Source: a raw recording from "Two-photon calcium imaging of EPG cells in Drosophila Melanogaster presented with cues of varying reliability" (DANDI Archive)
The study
The authors image EPG neurons, the head-direction (compass) cells of the Drosophila central complex, in head-fixed flies walking on an air-supported ball, with a visual stripe and/or wind as direction cues. They ask how cue reliability shapes the head-direction signal, and how cues are combined and learned. The collection covers cues of varying reliability.

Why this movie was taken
It is one of several open-loop recordings, three of them listed here from this fly. A bright stripe rotates around an adult female (60D05/GCaMP7f) regardless of her turns; its speed, direction and position are not given. GCaMP7f brightens with calcium, a proxy for activity. The protocerebral bridge runs across the frame; each half maps the full circle of directions. Top: two-photon fluorescence, mean of 12 planes. Bottom: same view, rise above each pixel's 20th percentile; leftover brain movement also shows. 138 frames, about 0.22 s apart, 0 to 29.88 s, two volumes averaged per frame. Only in-plane rigid motion was corrected (up to 3.8 raw px); depth is averaged away. Contrast is fixed; the view is rotated and possibly mirrored; no scale. Cumulative heading in degrees: 0 at 0 s, 65 at 5 s, 63 at 10 s, 86 at 15 s, 206 at 20 s, 260 at 25 s, 319 at 27 s.

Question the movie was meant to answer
How, if at all, does EPG activity across the bridge change over time while a stripe rotates independently of the fly's turns?

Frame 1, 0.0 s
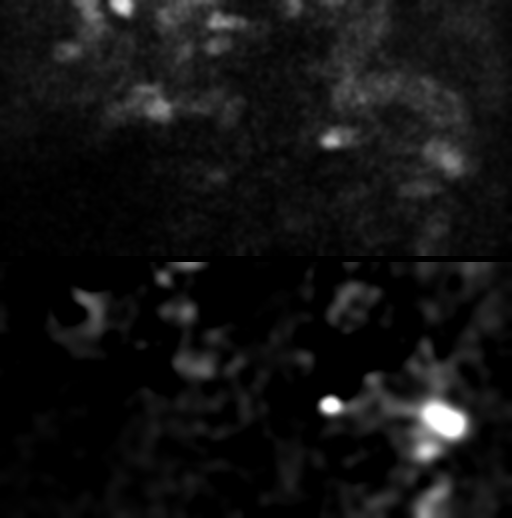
EPG neurons are the fly's compass cells. Each takes input in one wedge of the ellipsoid body and sends an axon to one glomerulus of the protocerebral bridge, so one bump in the ellipsoid body appears in the bridge as a matched peak in each half [PMC5440168]. In other work, recurrent excitation and broad inhibition confine that bump. Turning signals, carried largely by PEN neurons, shift it [PMC5440168], while visual ring neurons anchor it to cues through plastic inhibitory synapses [PMC12724720]. Here the stripe ignores the fly's turns, so those two inputs can disagree, and bump movement could follow the stripe, the turns, a mixture or neither.

The first moment probably does not show the bump. A compact spot near the midline and a saturated patch toward the lateral end stand out in one half, but very similar patches mark the first frame of this fly's other two recordings, whatever heading the EPG cells then held. They more likely come from tissue caught at a different depth as scanning starts. The opposite half shows only weak rises. One frame cannot reveal which cue is in control, and this one should not be used to place the bump.

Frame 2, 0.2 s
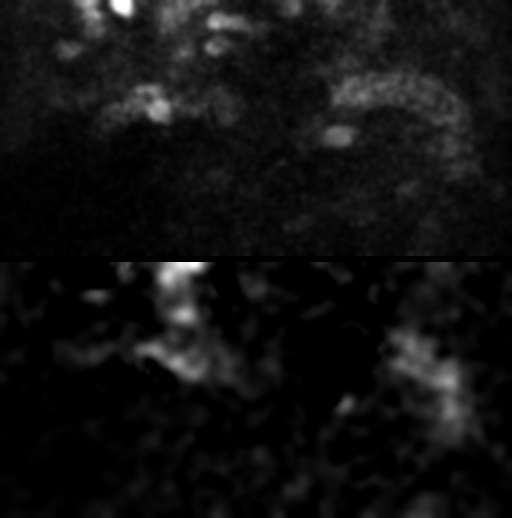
The EPG bump probably did not reorganise this fast; the brain settled into a different depth as scanning began. Within about 0.2 s the saturated lateral patch gives way to a weaker, broader rise along the outer part of that half's arch, and the compact spot nearer the midline fades. In flies GCaMP7f takes roughly 0.28 s to lose half its signal [PMC10060165], and structures outside the bridge change more across this step than at most later moments, which in-plane correction cannot remove. The first frame therefore says nothing about a wrap-around. The spot lies where the bridge could turn down below its medial arch, so it may be a medial glomerulus, or a soma or neurite; its fading here does not tell which.

The opposite half now has a moderate rise between its bright cluster and its medial end. In other work, one heading gives peaks at corresponding positions that shift the same way across both halves, so lateral activity in one half pairs with medial activity in the other. This pattern could be one bump, but the rise continues beyond the bridge and the tissue is still settling, so movement may contribute.

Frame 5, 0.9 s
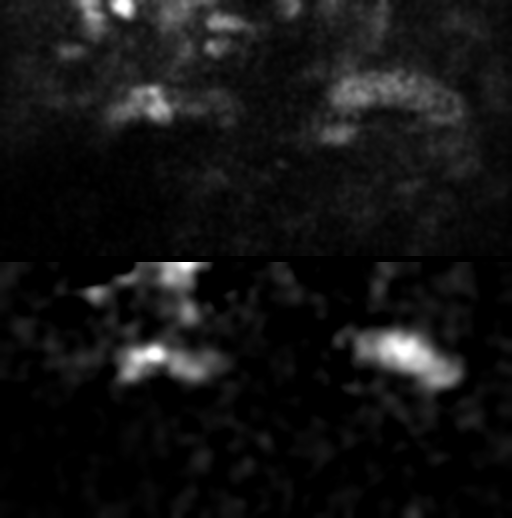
The EPG bump is now probably moving around the compass. In the half that was active laterally, calcium drains from the outer limb of the arch while activity builds farther in, ending as a strong peak near mid-arch. Over the same frames the opposite half's rise spreads outward and its peak shifts laterally, although a medial shoulder persists. Both peaks therefore travel the same way across the bridge, as expected if EPG cells representing one heading hand activity to their neighbours. This strengthens the one-bump reading from 0.2 s, because the change is progressive. Tissue outside the bridge is still settling, however, so brain movement in depth may contribute.

Recurrent excitation probably recruits the leading cells while inhibition silences the trailing ones; lingering GCaMP7f signal may broaden the peaks. Either PEN turning input or the stripe, through ring neurons, could drive the shift. The fly turns about 35 degrees in its first second, worth less than one glomerulus if each covers 45 degrees [PMC5440168]. Turning could therefore contribute, though the shift looks larger than that, and without stripe position I cannot separate the two.

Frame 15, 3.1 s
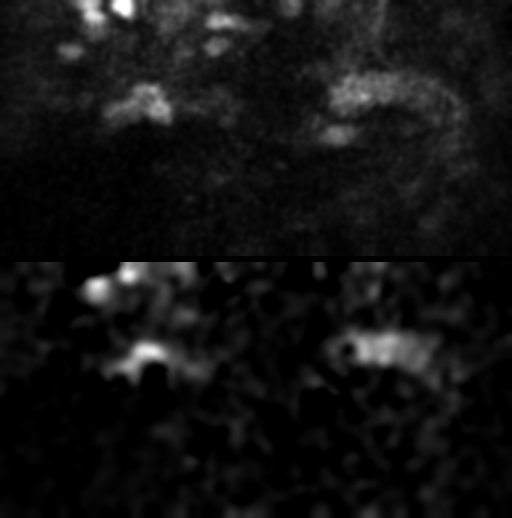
The EPG bump probably keeps drifting the same way, but more slowly and at lower amplitude. In the half with the full arch, calcium falls to about a third along the lateral limb, leaving a weaker, broader plateau over the mid-to-medial arch. In the opposite half, the medial shoulder fades unevenly while the mid-arch peak stays nearly in place. Both trailing sides therefore lose activity, as expected if inhibition silences cells left behind by one moving bump, with GCaMP7f decay slowing their visible dimming.

The stationary peak needs caution: since 1.1 s it has bordered a sharp below-baseline notch, and the tissue outside the bridge is displaced over the same period, so some of the pattern in this half comes from movement. The drift toward the medial arch in the other half is too large for that small sideways displacement to produce, though a change in depth could add to it.

The fly's heading is 35 degrees at 1 s, falls back to 9 at 2 s and reaches 32 at 3 s. The bump does not visibly reverse with that turn back, so turning alone does not explain this stretch and the stripe remains possible.

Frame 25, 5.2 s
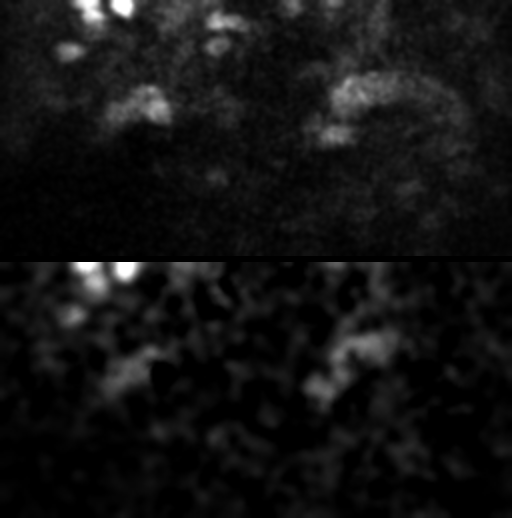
The EPG bump probably resumes its drift in the same direction, while its amplitude rises and falls. In the half with the full arch, calcium recovers near mid-arch by 4.1 to 4.4 s, then favours the medial arch more at 4.8 s; by 5.2 s a weaker rise occupies the medial arch and the lateral limb is quiet. The opposite half's peak moves laterally between 4.6 and 4.8 s and stays there as it fades. This coordinated shift supports one bump better than the stationary peak at 3.1 s did.

Both halves dim at 3.5 to 3.7 s, recover, then weaken again. Shared drive to EPG cells could do this, or the bump could briefly leave the parts of the bridge that show best. The brain's sideways displacement has ended by 3.5 s, although tissue around the bridge is still slowly settling, so displacement explains these dips less well. The rise now reaching the spot below the medial arch is continuous with the arch, as expected if that spot is the bridge's medial end.

Heading climbs steadily from 32 degrees at 3 s to 65 at 5 s. The drift therefore accompanies turning in one direction, as PEN input could produce, without excluding the stripe.

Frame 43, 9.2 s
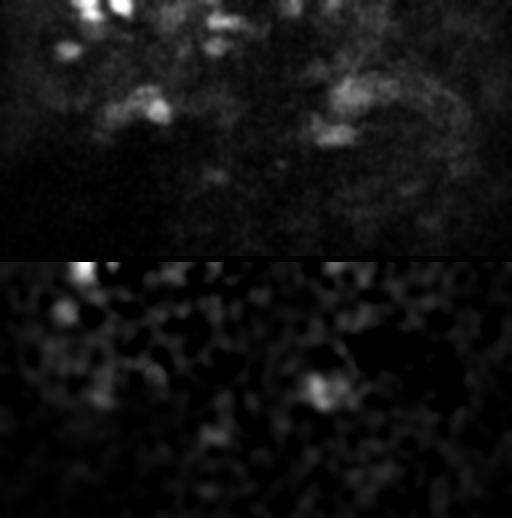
The EPG bump probably reaches the medial end of the full-arch half, while arch activity comes and goes. Calcium there recovers along the medial arch at 6.5 s, then falls; from 7.2 s the rise is concentrated in the spot below the medial arch, and by 9.2 s much of the arch is at or below baseline. The opposite half brightens briefly at 6.5 s too and keeps a faint but persistent rise toward its lateral end, the place expected to pair with a medial peak.

Because the spot takes over as the arch fades and joins it in between, it is probably a medial part of the bridge. Surrounding tissue is steady here, so displacement is a weaker explanation.

Heading rises from 65 degrees at 5 s to 103 at 8 s, so the slow move to the medial end accompanies turning in the same direction as the earlier drift, and PEN input could drive it.

A faster rhythm rides on it: mid-arch activity sinks near 3.7, 5.7, 7.4 and 9.2 s, about 1.9 s apart. In another fly of this dataset, also shown an open-loop stripe, the EPG bump circled the bridge every 1.9 s even while that fly stood still, so stripe input probably sets this rhythm too.

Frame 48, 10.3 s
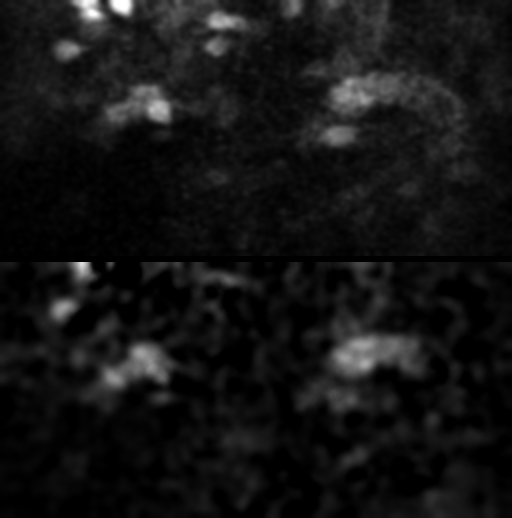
The EPG bump probably reverses and strengthens rather than wrapping around. In the full-arch half, calcium first occupies the spot below the medial arch, reaches the medial arch by 9.4 to 9.8 s, then spreads to mid-arch at 10.3 s, as the below-baseline region there disappears. The opposite half's rise starts laterally and extends inward to its bright cluster by 10.0 s. Both halves thus shift the same way across the bridge, opposite to the earlier drift, and both peaks of the matched pair are now strong.

The handover from spot to arch fits a medial glomerulus passing activity to its neighbours. The gain is quick, but tissue outside the bridge changes no more than usual, so a depth shift is not needed to explain it. It also falls where the roughly 1.9 s rhythm would return activity to the arch.

The fly has turned back: heading falls from 103 degrees at 8 s to 82 at 9 s and 63 at 10 s. The slow direction of the bump thus reverses with the turn, as expected of PEN input, while a steadily rotating stripe could account for the faster brightening but not for this reversal.

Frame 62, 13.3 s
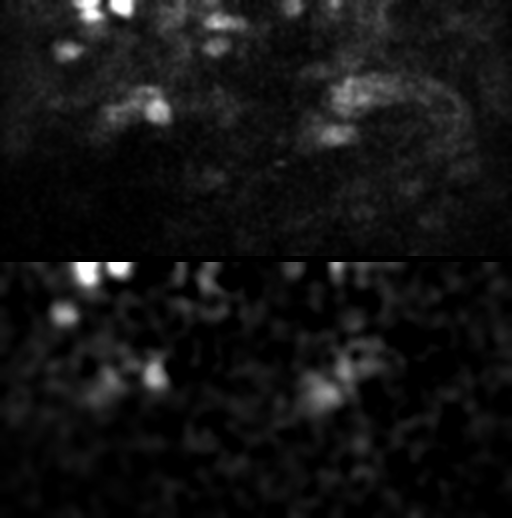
The EPG bump strengthens, largely holds its place, then shifts back toward the medial end. Calcium peaks in both halves at 10.7 s, dips together at 11.3 s and recovers by 11.8 s, staying over the medial-to-mid arch of the full-arch half and the cluster and lateral end of the opposite half until about 12.2 s. The repeated paired peaks, with steady tissue around the bridge, make the gain at 10.3 s more likely to be neural.

By 13.3 s the arch has faded and the spot below its medial end leads again. In the opposite half the cluster dims to less than half, while the rise at its lateral end is as strong as at 11.8 s. That is the partner expected of a medial peak, so a second reversal explains this better than a simple loss of amplitude, although the total signal also falls.

Heading sinks from 63 degrees at 10 s to 41 at 12 s while the bump is farthest from the medial end, then jumps to 78 by 13 s as the bump goes back. This is the third time the slow shift has followed the turn's direction. The dips near 11.3 and 13.3 s continue the roughly 1.9 s rhythm, which probably comes from the stripe.

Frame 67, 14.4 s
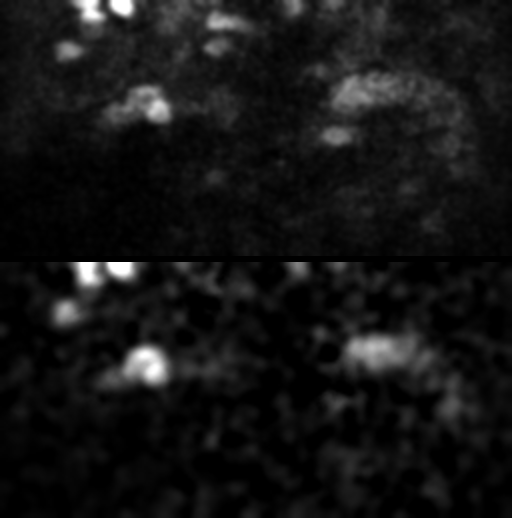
The EPG bump recovers and probably shifts in the same direction as at 10.3 s. In the full-arch half, calcium leaves the spot below the medial arch unevenly, while mid-arch rises by 13.5 s, weakens through 14.0 s, then strengthens by 14.4 s with a faint extension down the lateral limb. In the opposite half, activity grows in the cluster and at its compact bright spot as its lateral tail shrinks. Both halves dim around 14.0 s and recover together, restoring the matched pattern.

The spot's fading while the arch fills still fits a medial glomerulus being silenced as the bump leaves it. Tissue outside the bridge is steady here, so a depth shift is not needed.

Heading is 78 degrees at 13 s and 76 at 14 s, so this shift happens with almost no net turn. Turning input through PEN neurons is therefore an unlikely driver. The arch refills about 1.9 s after it did at 12 s or so, so the stripe, acting through ring neurons, is the more likely cause; recurrent EPG excitation would keep the bump intact as it is moved.

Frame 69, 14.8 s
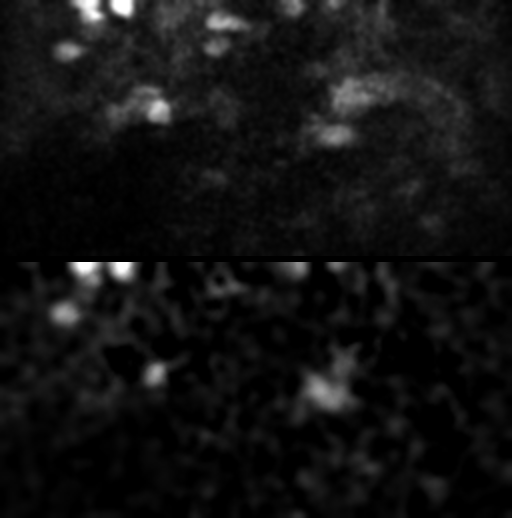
EPG activity leaves the arch again, probably because the bump moves on into the bridge's medial end. In the full-arch half, the rise over the medial-to-mid arch halves by 14.6 s and is nearly gone by 14.8 s, except for a short remnant joining the spot below the medial end, which brightens more than fourfold. The opposite half loses its broader rise and is left with one compact spot between its cluster and its medial end.

A bump passing into a final medial glomerulus should have moved the opposite peak laterally, and no lateral peak appears, so the match is incomplete. That lateral end is only dimly imaged, which may hide it. The arch dims over about 0.4 s, fast for GCaMP7f but not impossible, as its half-decay in flies is roughly 0.28 s [PMC10060165] and subtracting a baseline exaggerates the fall.

Tissue outside the bridge changes less than usual across this loss, so displacement in depth is not a good explanation. Arch and spot trade places as two stations of one moving bump would. The loss comes about 1.9 s after the fading that began near 13 s, in step with the rhythm attributed to the stripe.

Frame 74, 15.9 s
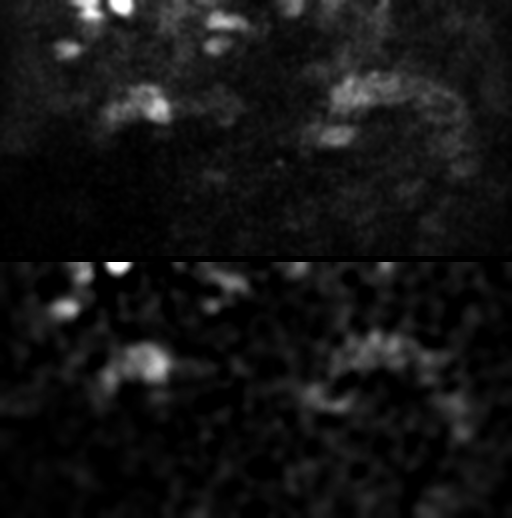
The EPG bump returns to the arch, probably by wrapping around from the bridge's medial end to its lateral end. Until 15.5 s calcium stays in the spot below the medial arch and the compact spot of the opposite half. The first then fades as a broad rise appears by 15.7 s from mid-arch down the lateral limb; by 15.9 s it is centred nearer mid-arch. Meanwhile the opposite half's cluster strengthens and spreads, restoring a roughly matched pattern.

The limb and its tip light before the medial arch refills, the order expected when the bump leaves one end of a half and re-enters at the other. Nearly the whole limb appears within about 0.2 s, but in another fly of this dataset, whose bump plainly circled the bridge every 1.9 s, most of one half's arch also lit within about that time. Tissue outside the bridge changes no more than usual, so a return from depth is less likely.

Heading goes from 86 degrees at 15 s to 77 at 16 s, so the fly hardly turns. PEN input would not carry a bump around the circle here; the rotating stripe is the likelier driver.

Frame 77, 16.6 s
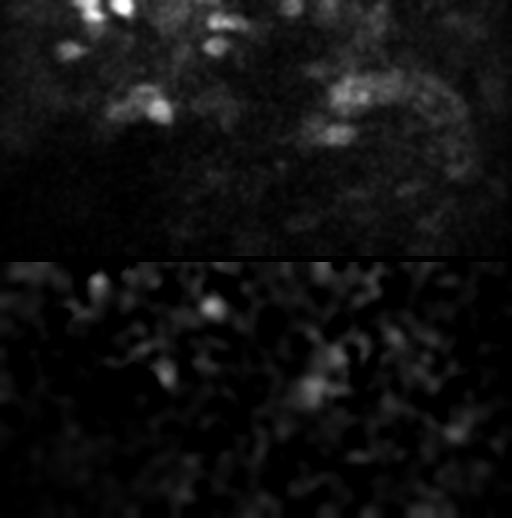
The EPG bump holds roughly its place until 16.4 s, then the signal collapses in a step that mixes bump movement with real displacement of the brain. The opposite half keeps a strong cluster through 16.4 s. In the full-arch half, calcium extends down the lateral limb at 16.1 s, then favours mid-arch by 16.4 s, as expected of a bump that has re-entered laterally and is moving medially again. By 16.6 s both rises are almost gone, leaving the compact spot in one half and a faint rise around and below the medial arch in the other.

Losing most of a strong GCaMP7f peak within about 0.2 s is faster than the indicator should allow. Here alone among the recent losses, tissue outside the bridge also changes sharply, three times more than usual, and shifts sideways, so displacement clearly contributes.

Yet the loss comes about 1.9 s after the one at 14.8 s, on the beat that the stripe probably sets, so the arch was probably due to empty anyway. Heading rises from 77 degrees at 16 s to 108 at 17 s, so a turn begins around now and could also act on the bump.

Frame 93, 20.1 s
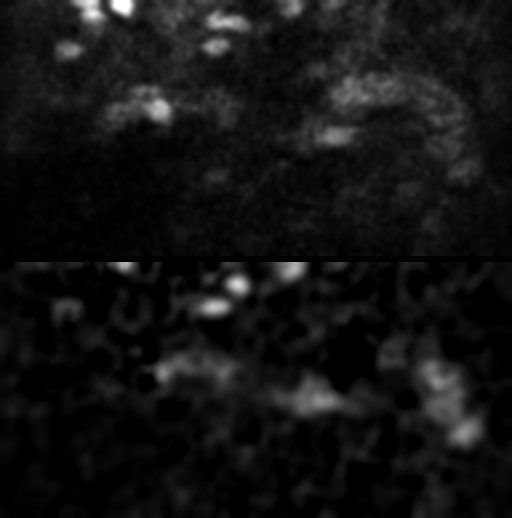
The EPG bump probably circles on in the direction of the early drift, ending as it wraps from the medial to the lateral end. After the 16.6 s collapse, calcium gathers in the spot below the medial arch, refills much of the full arch by 17.7 s and favours mid-arch and the lateral limb at 18.3 s. It then leaves the arch for the spot, which dominates from 18.8 to 19.8 s; the limb's tip joins it from 19.4 s, and by 20.1 s tip and limb are strong while the medial arch lies below baseline. In the opposite half, a cluster at 18.3 s gives way to a band reaching toward the midline at 20.1 s.

Spot, tip and opposite medial band together are what a bump straddling the wrap-around would give; another fly of this dataset shows the same three-part pattern as its bump crosses from one end to the other. The brain stays near its new position after 16.6 s, yet the arch refills, so displacement does not explain the 19.0 s gap.

Arch losses are again about 2 s apart, the pace attributed to the stripe. Heading also rises, from 108 degrees at 17 s to 206 at 20 s, the same sign as during the early drift, so PEN input could add to the movement.

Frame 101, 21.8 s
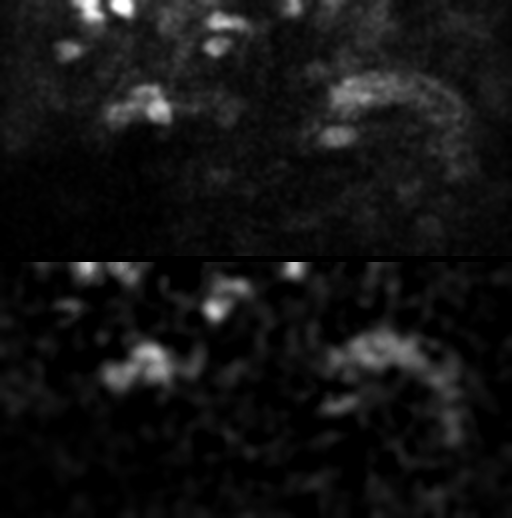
The EPG bump probably moves on medially from the lateral end, in the direction of the early drift, then completes another lap that is only partly visible. In the full-arch half, calcium drains from the lateral limb as mid-arch and medial arch brighten near 20.5 s, then both halves are weak by 20.9 to 21.2 s, with faint rises left in the spot and at the limb's tip. By 21.6 s a rise spans nearly the whole arch, and by 21.8 s it favours the medial-to-mid arch. In the opposite half, the band toward the midline gives way to the compact spot, then to a cluster reaching farther laterally. These matched shifts suit one bump.

The gap at 20.9 to 21.2 s fits the bump passing the medial end and wrap-around, although the spot brightens little this time, so a fall in EPG drive may contribute. Tissue outside the bridge changes little, so displacement is less likely. The gap comes about 1.9 s after the 19.0 s one.

Heading slips from 206 degrees at 20 s to 192 at 21 s and 190 at 22 s. The bump moves on regardless, opposite to what that small turn back would ask for, so stripe input is the better explanation.

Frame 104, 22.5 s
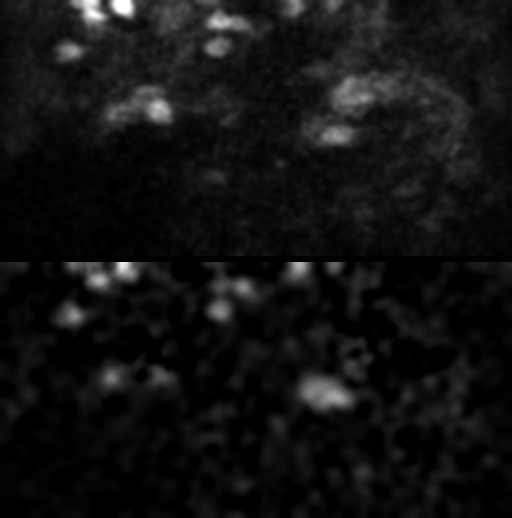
EPG activity leaves the arch again, on the same beat, and the bump has probably reached the medial end of the full-arch half. Calcium falls first at the medial arch, leaving mid-arch and the lateral limb raised at 22.0 s. They then fade as the spot below the medial arch brightens by 22.2 s and dominates at 22.5 s. A smoothly sweeping bump should have silenced the limb first, so this step is not a clean handover; frames about 0.22 s apart blur a bump that crosses the arch this fast.

The opposite half shrinks from a cluster to its compact spot, then to two faint patches, the lateral one slightly brighter. That is only weak support for a matched lateral shift. The spot's rise broadens toward the midline, which fits bridge tissue there becoming active; a real fall in EPG drive could add to the dimming.

Tissue outside the bridge is steady across this loss, so movement in depth is a poor explanation. The spacing of about 1.9 s since the last gap favours the stripe. Heading rises from 190 degrees at 22 s to 221 at 23 s, so a turn may help, but it is too small to carry the bump so far.

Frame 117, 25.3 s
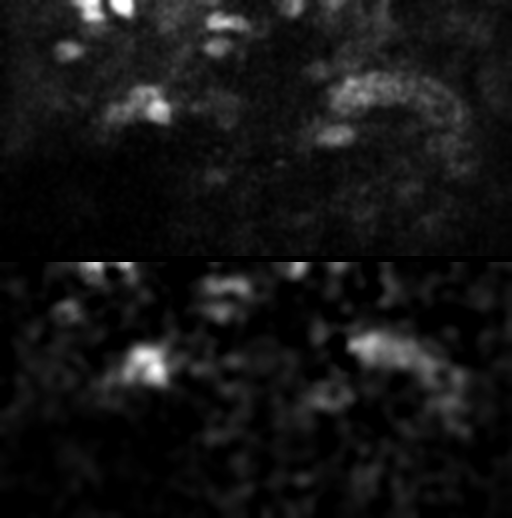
EPG activity returns to the arch, most strongly over its medial-to-mid part, after an incomplete recovery and a second loss. The opposite half's cluster brightens by 23.1 to 23.3 s, with modest rises at mid-arch and along the lateral limb. By 24.4 s both halves have faded, the spot below the medial arch dominates and a faint rise marks the limb's tip; by 25.3 s arch and cluster are strong together, with a weaker tail down the limb, while the spot is weaker.

Spot and arch keep alternating without a fully visible sweep, but they do so in opposite phase and on a steady beat of about 1.9 s, as two stations on one bump's circuit would. The tip's rise at 24.4 s, before the arch refills, fits the wrap-around between the bridge's two ends. Tissue outside the bridge stays steady through loss and recovery, so displacement in depth is not the likely cause. Changes in shared drive may still alter the peak's strength, since the recovery at 25.3 s is clearly larger than the one at 23.3 s.

Heading rises from 221 degrees at 23 s to 254 at 24 s, then only to 260 at 25 s. The return to the arch happens during that pause, so stripe input explains it better than turning.

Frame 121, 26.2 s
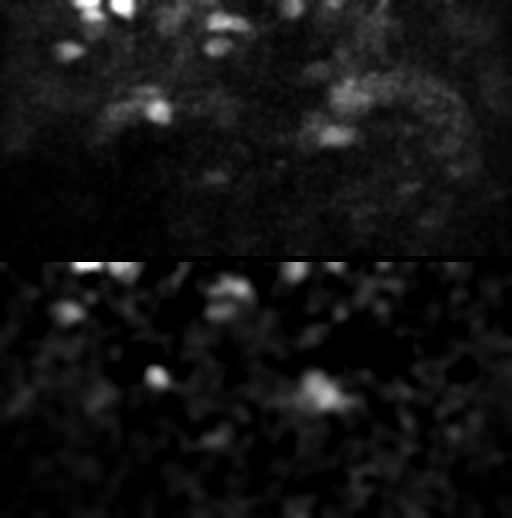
The EPG bump probably sweeps medially along the full-arch half, in the direction of the early drift, and passes into the spot below its medial end. Calcium in both halves peaks at 25.5 s. The lateral limb then dims first, and a faint link joins the medial arch to the spot below it by 25.7 s. The arch fades at 26.0 s and falls below baseline by 26.2 s as the spot brightens. The opposite half extends laterally before fading to its compact spot and a faint, more lateral patch.

This order suits neighbouring EPG cells handing over activity better than the 22.5 s exchange did, so the spot as a medial glomerulus gains support. The arch empties over about 0.7 s, which GCaMP7f can follow. The matching lateral peak is weak, but that end of the opposite half is dimly imaged. Tissue outside the bridge changes no more than usual, so depth movement is not needed.

Heading moves only from 260 degrees at 25 s to 265 at 26 s, far too little for PEN turning input to carry the bump along the arch. The loss comes about 1.9 s after the one at 24.4 s, so the rotating stripe is the likelier driver.

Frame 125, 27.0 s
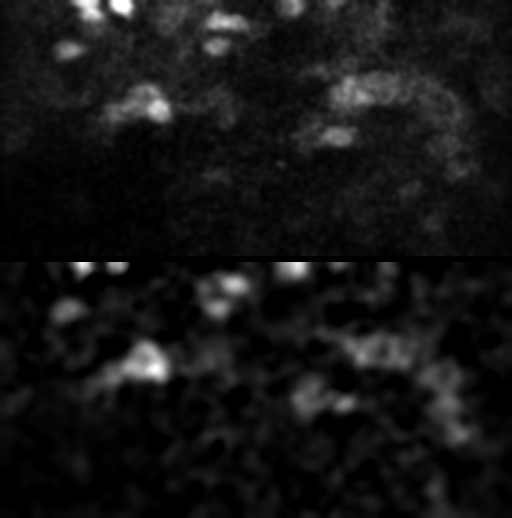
The EPG bump holds near the medial end of the full-arch half, then probably wraps around to its lateral limb and mid-arch. Through 26.6 s the spot below the medial arch stays bright and sends a link up toward the arch. The opposite half's compact spot dims as its fainter lateral patch strengthens, supporting a bump at the medial end. By 26.8 s the spot weakens, and by 27.0 s the arch, limb and opposite cluster are raised together.

A wrap-around should light the limb and move the opposite peak toward the midline. The limb and its tip do rise, and the opposite half's medial band doubles, though its cluster remains much stronger. Mid-arch rises at almost the same time, as expected if the bump crosses the limb within a frame or two. Surrounding tissue is steady, so a return from depth is less likely.

In other work, about eight glomeruli cover the circle, roughly 45 degrees each [PMC5440168], so this fly's 54-degree turn between 26 and 27 s should move the bump little more than one glomerulus at unity gain. Turning alone would not explain a full wrap, and the arch refills on the 1.9 s beat, so stripe input is favoured.

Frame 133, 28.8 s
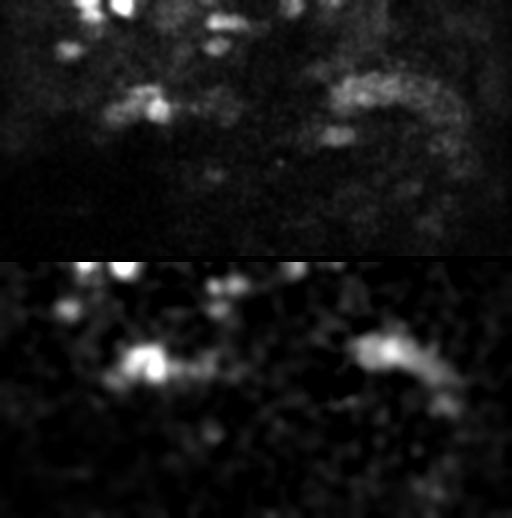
The EPG bump probably stays on the arch for longer than in earlier cycles and sharpens around mid-arch. In the full-arch half, mid-arch is already strong at 27.5 s, together with the opposite cluster; activity then weakens without leaving and shifts between the medial-to-mid arch and the lateral limb. A link to the spot below returns briefly at 28.1 s, then fades as the whole arch rises by 28.6 s. By 28.8 s a strong mid-arch peak stands out, while the medial end, the spot and the limb's tip are weak. The opposite half brightens too and extends toward the midline.

The dip near 28.1 to 28.4 s comes about 2 s after the loss at 26.4 s, but the spot brightens only slightly and the arch stays well above baseline. The bump may have paused or turned back before the medial end on this beat, or a lap may be blurred.

Simultaneous gain and narrowing could reflect recurrent excitation strengthening the peak while inhibition suppresses its flanks. Tissue outside the bridge is steady until the last few frames, so depth movement explains little of this, although the rapid final gain leaves it possible.

No heading is given after 27 s, so turning and stripe input cannot be separated.

